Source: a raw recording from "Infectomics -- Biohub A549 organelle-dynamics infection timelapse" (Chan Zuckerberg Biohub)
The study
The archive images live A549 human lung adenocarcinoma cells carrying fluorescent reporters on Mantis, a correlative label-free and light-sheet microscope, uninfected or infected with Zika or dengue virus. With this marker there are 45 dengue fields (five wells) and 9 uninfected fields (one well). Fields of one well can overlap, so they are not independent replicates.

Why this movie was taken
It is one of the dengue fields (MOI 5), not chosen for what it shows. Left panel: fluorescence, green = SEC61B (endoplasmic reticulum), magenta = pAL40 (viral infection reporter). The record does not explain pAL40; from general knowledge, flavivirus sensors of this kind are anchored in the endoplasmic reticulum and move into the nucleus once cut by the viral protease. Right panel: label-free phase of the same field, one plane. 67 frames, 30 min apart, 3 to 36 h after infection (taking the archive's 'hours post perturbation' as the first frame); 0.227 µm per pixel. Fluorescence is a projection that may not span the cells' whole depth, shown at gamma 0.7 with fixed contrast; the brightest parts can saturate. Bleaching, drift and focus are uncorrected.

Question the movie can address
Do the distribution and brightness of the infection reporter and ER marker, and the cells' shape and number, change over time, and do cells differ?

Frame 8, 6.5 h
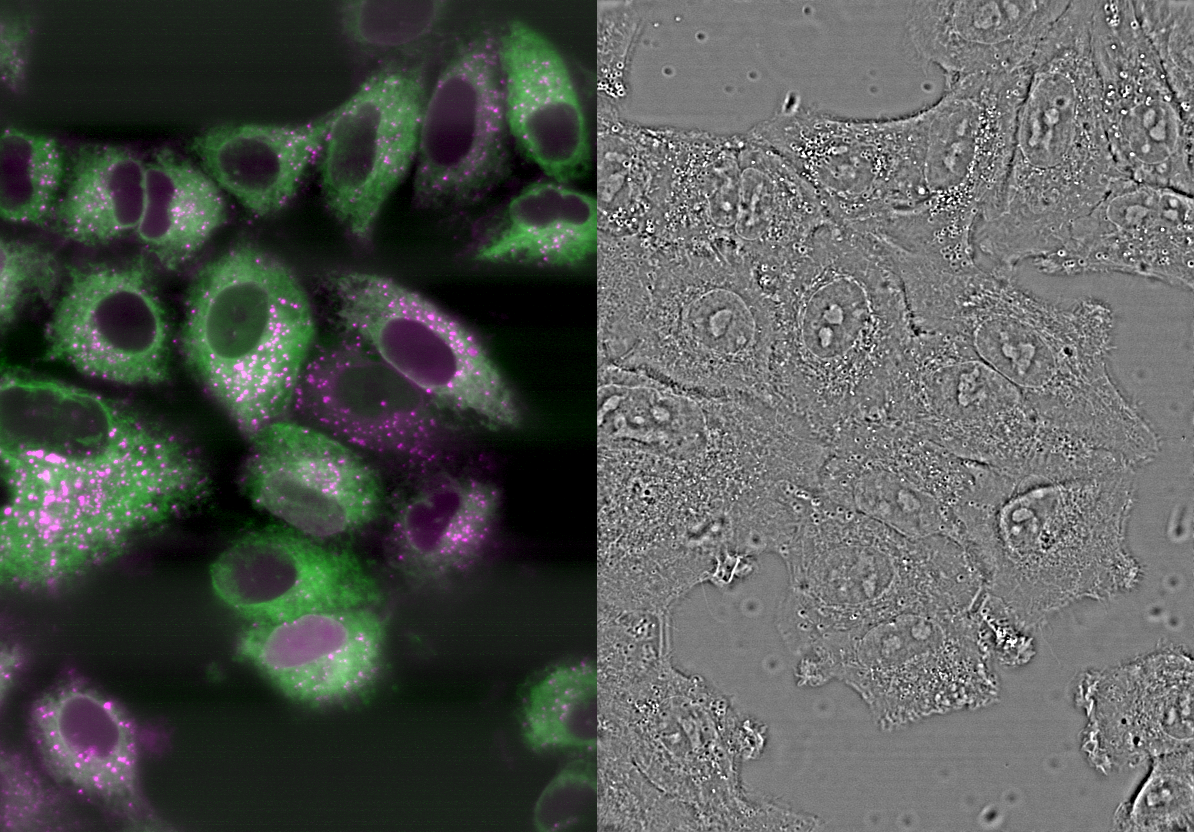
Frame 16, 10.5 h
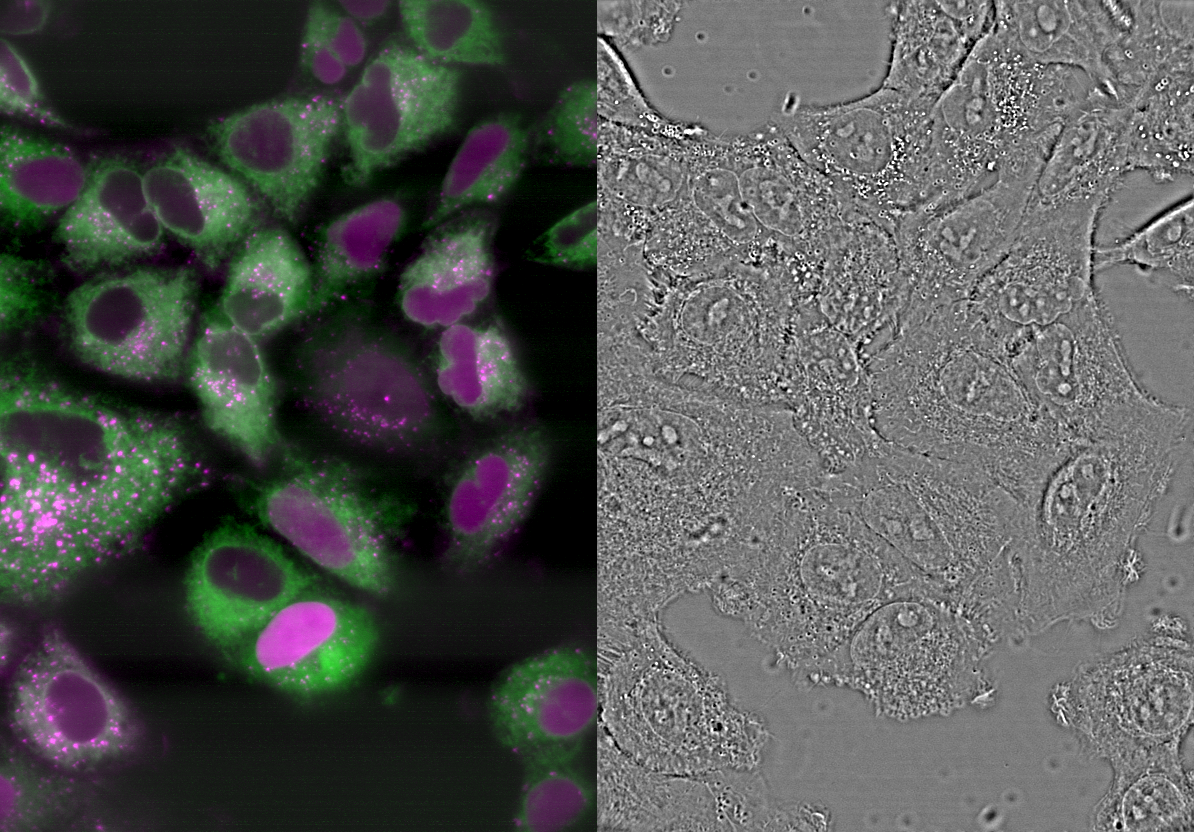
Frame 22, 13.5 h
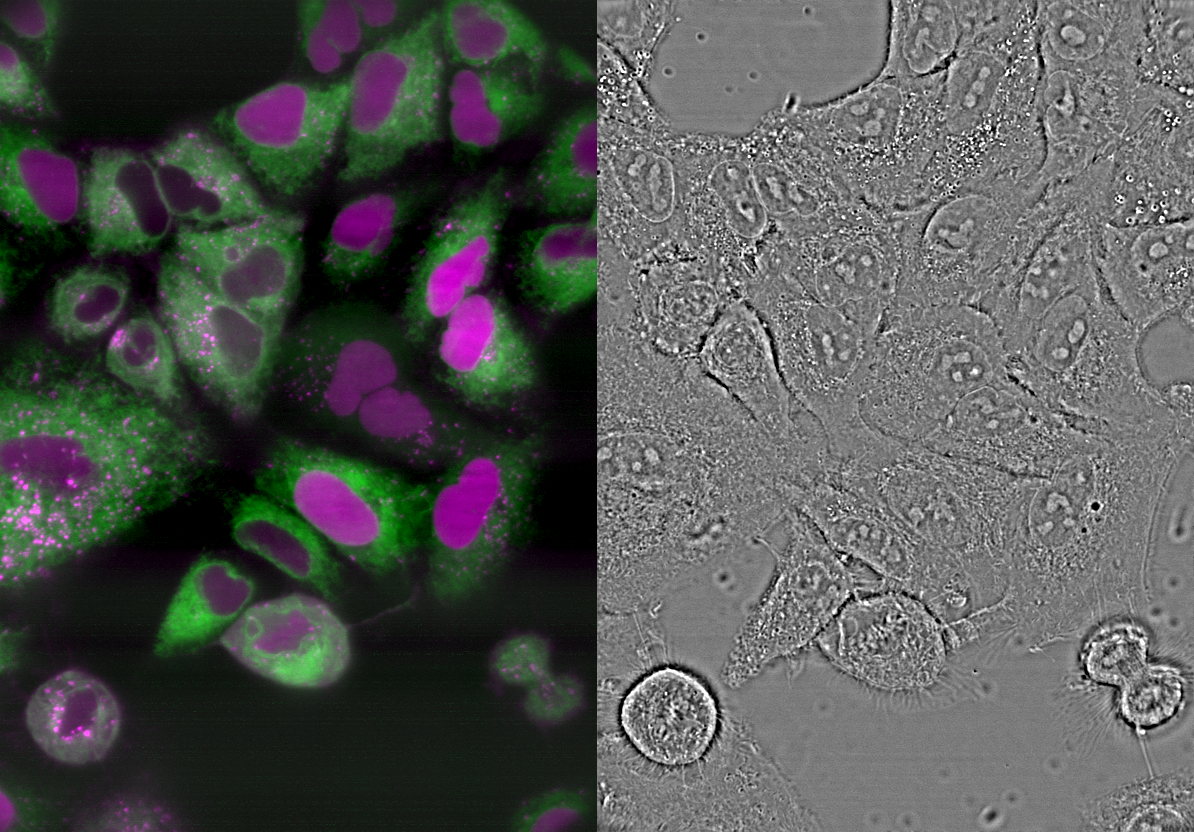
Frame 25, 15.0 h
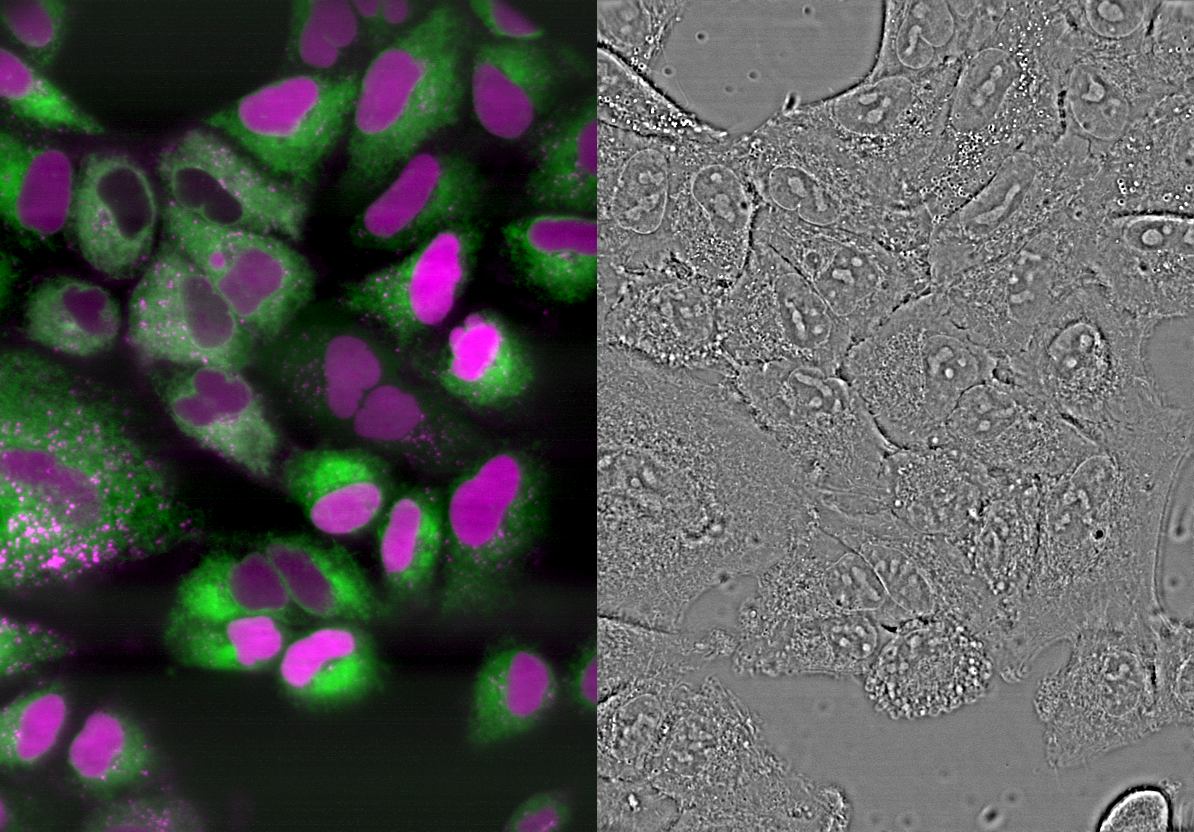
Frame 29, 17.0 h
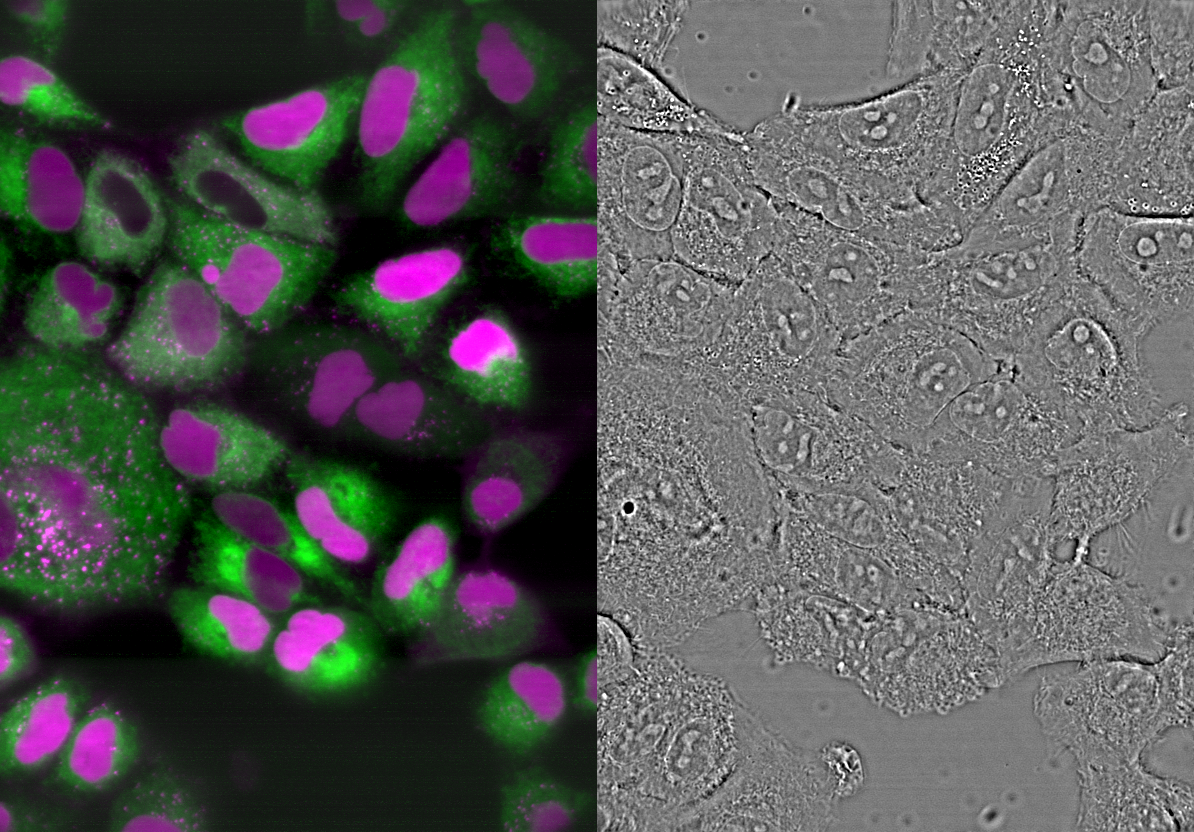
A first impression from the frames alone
Sisters sharing a birth and a well split: one releases pAL40 to its nucleus after about 28-30 h, the other still excludes it at 36 h. Frames: both sisters hold pAL40 over the SEC61B network, with dark nuclei, for about a day. From about 28-30 h the right sister's nucleus fills and its cytoplasm clears without division; the left stays cytoplasmic while nearly every other nucleus is positive. Established: if MOI 5 held here, Poisson statistics predict under 1% of cells without an infectious unit, so a cell spared for a day is unexpected. Inference: inherited reporter load and imaging exposure are poor explanations. Late secondary infection of one sister, a restricted infection that escapes late, or unequal inheritance of very few genomes at division could explain it. The delay is long enough for progeny virus from neighbours to be the source.

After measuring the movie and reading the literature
Sister cells split late in dengue reporter response
In one pair of sister cells among mostly responding neighbours, the dengue sensor stayed out of both nuclei for about a day, then filled one sister's nucleus from about 28 hours while the other still excluded it at 36 hours; why is untested.

What is missing comes first. There is no stain for virus, no block of entry after the first wave, no protease-dead reporter and too few sister pairs for statistics. The cause of this split is untested; the event itself is seen, in one pair in one movie.

One cell rounds at 4.0 h and is two daughters at 4.5 h. Until 17 h their nuclear-to-cytoplasmic pAL40 ratios match, 0.52 and 0.51. The left sister ends at 0.51. The right passes 1 from 28 h and reaches 3.8. Its nucleus averages 26 early, 17 at 22-26 h, 24 at 26-28 h, 32 at 28-30 h, then 82 at 35.5 h. Filling is therefore secure from about 28 h, as the first reader said. Its earlier ratio drift is cytoplasmic dimming. Its fastest rise, 9.9 units/h, is below three first-wave neighbours (32-34) but equal to a fourth (9.8), so slowness is not distinctive.

Could image processing make this? The projection may miss depth, and haze or shape change can shift ratios, most plausibly before 28 h. It is a poor account of the late rise: the nucleus triples or more while its sister in the same frames changes from 21 to 25 and off-cell background stays near 5-10. The gamma was inverted and these values are unsaturated. Excerpting is not an issue, since all 67 frames were available. A converted neighbour touches the cell for part of the time and may add some light.

At 25 h about 130 nuclei are filled in four dengue fields and 4 reporter-carrying cells are not: these sisters, one in B3 and one weak cell in A4 (by eye; the automatic counter failed on uninfected fields). The exact event recurs in 0 of 3 other dengue fields. In B3 a touching pair parts at 9-10.5 h, but its birth was not filmed; the hold-out divides near 28 h and its nucleus gains weakly, to a ratio near 1. I saw no filled nuclei in the viewed frames of two uninfected fields.

The simplest account is one escape, by the mother, then late infection of one daughter (about 50%). Late escape of a restrained infection (25%) cannot be excluded. Against the first account, the left sister and the B3 cell stay unconverted near converted cells, and the right cell's cytoplasm dims hours before its nucleus fills.

The nearest paper opened, PMC9640912, reports the reporter's usual onset near 8 h and none in mock cells. PMC8402812 reviews variable and abortive infection. What remains new is one measured sister pair, without a mechanism.

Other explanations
1. First-wave infection restrained in both cells and escaping late in R: 25%. For: R's early cytoplasmic dimming; weak late nuclear gain in the B3 hold-out (nucleus 19 at 16.5 h to 35-45 late, ratio near 1). Against: no earlier nuclear gain in R. R's rise rate does not discriminate, since one first-wave neighbour is as slow. Not separable here.
2. Unequal inheritance of few genomes at 4.5 h: 8%. Explains a split, not a 23 h delay. The B3 pair fits better but its division was not filmed.
3. Non-viral nuclear leakage or stress: about 6%. SEC61B stays out of R's nucleus (green ratio about 0.2); 0 of 2 uninfected fields show filling. No protease-dead control. A neighbour dies beside R at 29.5 h, after the ratio passes 1, so it is not the trigger, but could influence the later rise.
4. Reporter in L not cleavable or L different otherwise: about 5%. L's cytoplasmic pAL40/SEC61B rises from about 0.6 to 1.1 after 25 h, unexplained.
5. Projection, haze, focus, bleaching or display producing the whole late rise: about 3%. Likely contributors to R's ratio drift before 28 h.
Remaining 3%: unlisted.

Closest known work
Nearest opened: PMC9640912 (FlavER; passages read). Same: ER-anchored, protease-cleaved, NLS reporter imaged live in dengue-infected cells; onset about 8 h, half-maximum about 14 h on average, no gain in mock cells, none with inactive protease. Differs: U2OS, to 24 h, and no sister tracking or late converters in the passages read. Left as new: one sister pair sharing late exclusion and then splitting, in A549.
PMC8402812 (review; opened, passages): wide cell-to-cell variation in infection; in coxsackievirus the first translation phase lasts 12 min to over 4 h and 15-20% of infected cells at low MOI never switch to replication; variable dengue and Zika RNA loads. No dengue sister pair in the passages read.
Abstracts only, not opened: PMC8100109 (poliovirus single-cell kinetics), PMC5671993 (HSV-1 onset varies by over 3 h), PMC5676043 (cell-cycle-linked proteins and HSV-1 success), PMC4697819 (phage P22: unlike daughters by episome inheritance), PMC12336820 (flavivirus protease cleavage reporter).

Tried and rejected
- My first onset estimate (26-28 h): withdrawn; R passes its own early level only after 28 h and L shares part of the earlier rise.
- R's fill rate as abnormal (6 against 20-35/h): withdrawn; that compared an average with peak rates. Like for like, 9.9/h lies next to the slowest of four neighbours, 9.8/h.
- Filled-nucleus counter: fails its control. It marks 6 and 14 objects at 25 h in the two uninfected fields (3 and 16 at 35.5 h), where I see bright cytoplasm and no filled nuclei in the frames viewed; used only as a guide to a by-eye count.
- Dark-nucleus detector: sees few cells, favours unfilled nuclei and returned undefined ratios in some frames. No uninfected ratio above 1.2, but two at 0.8-1.0 in one uninfected field (frame 28). That frame shows no filled nucleus by eye; the two objects were not individually identified.
- Poisson at MOI 5: e^-5 = 0.67% is correct arithmetic, but nominal MOI depends on the titration cells. About 3% unfilled at 25 h (4 of about 134) exceeds it, but includes cells dividing, so it is no clean test.
- Sister correlation statistic: not run.
- L's small late nuclear rise: no ratio change, not called conversion.

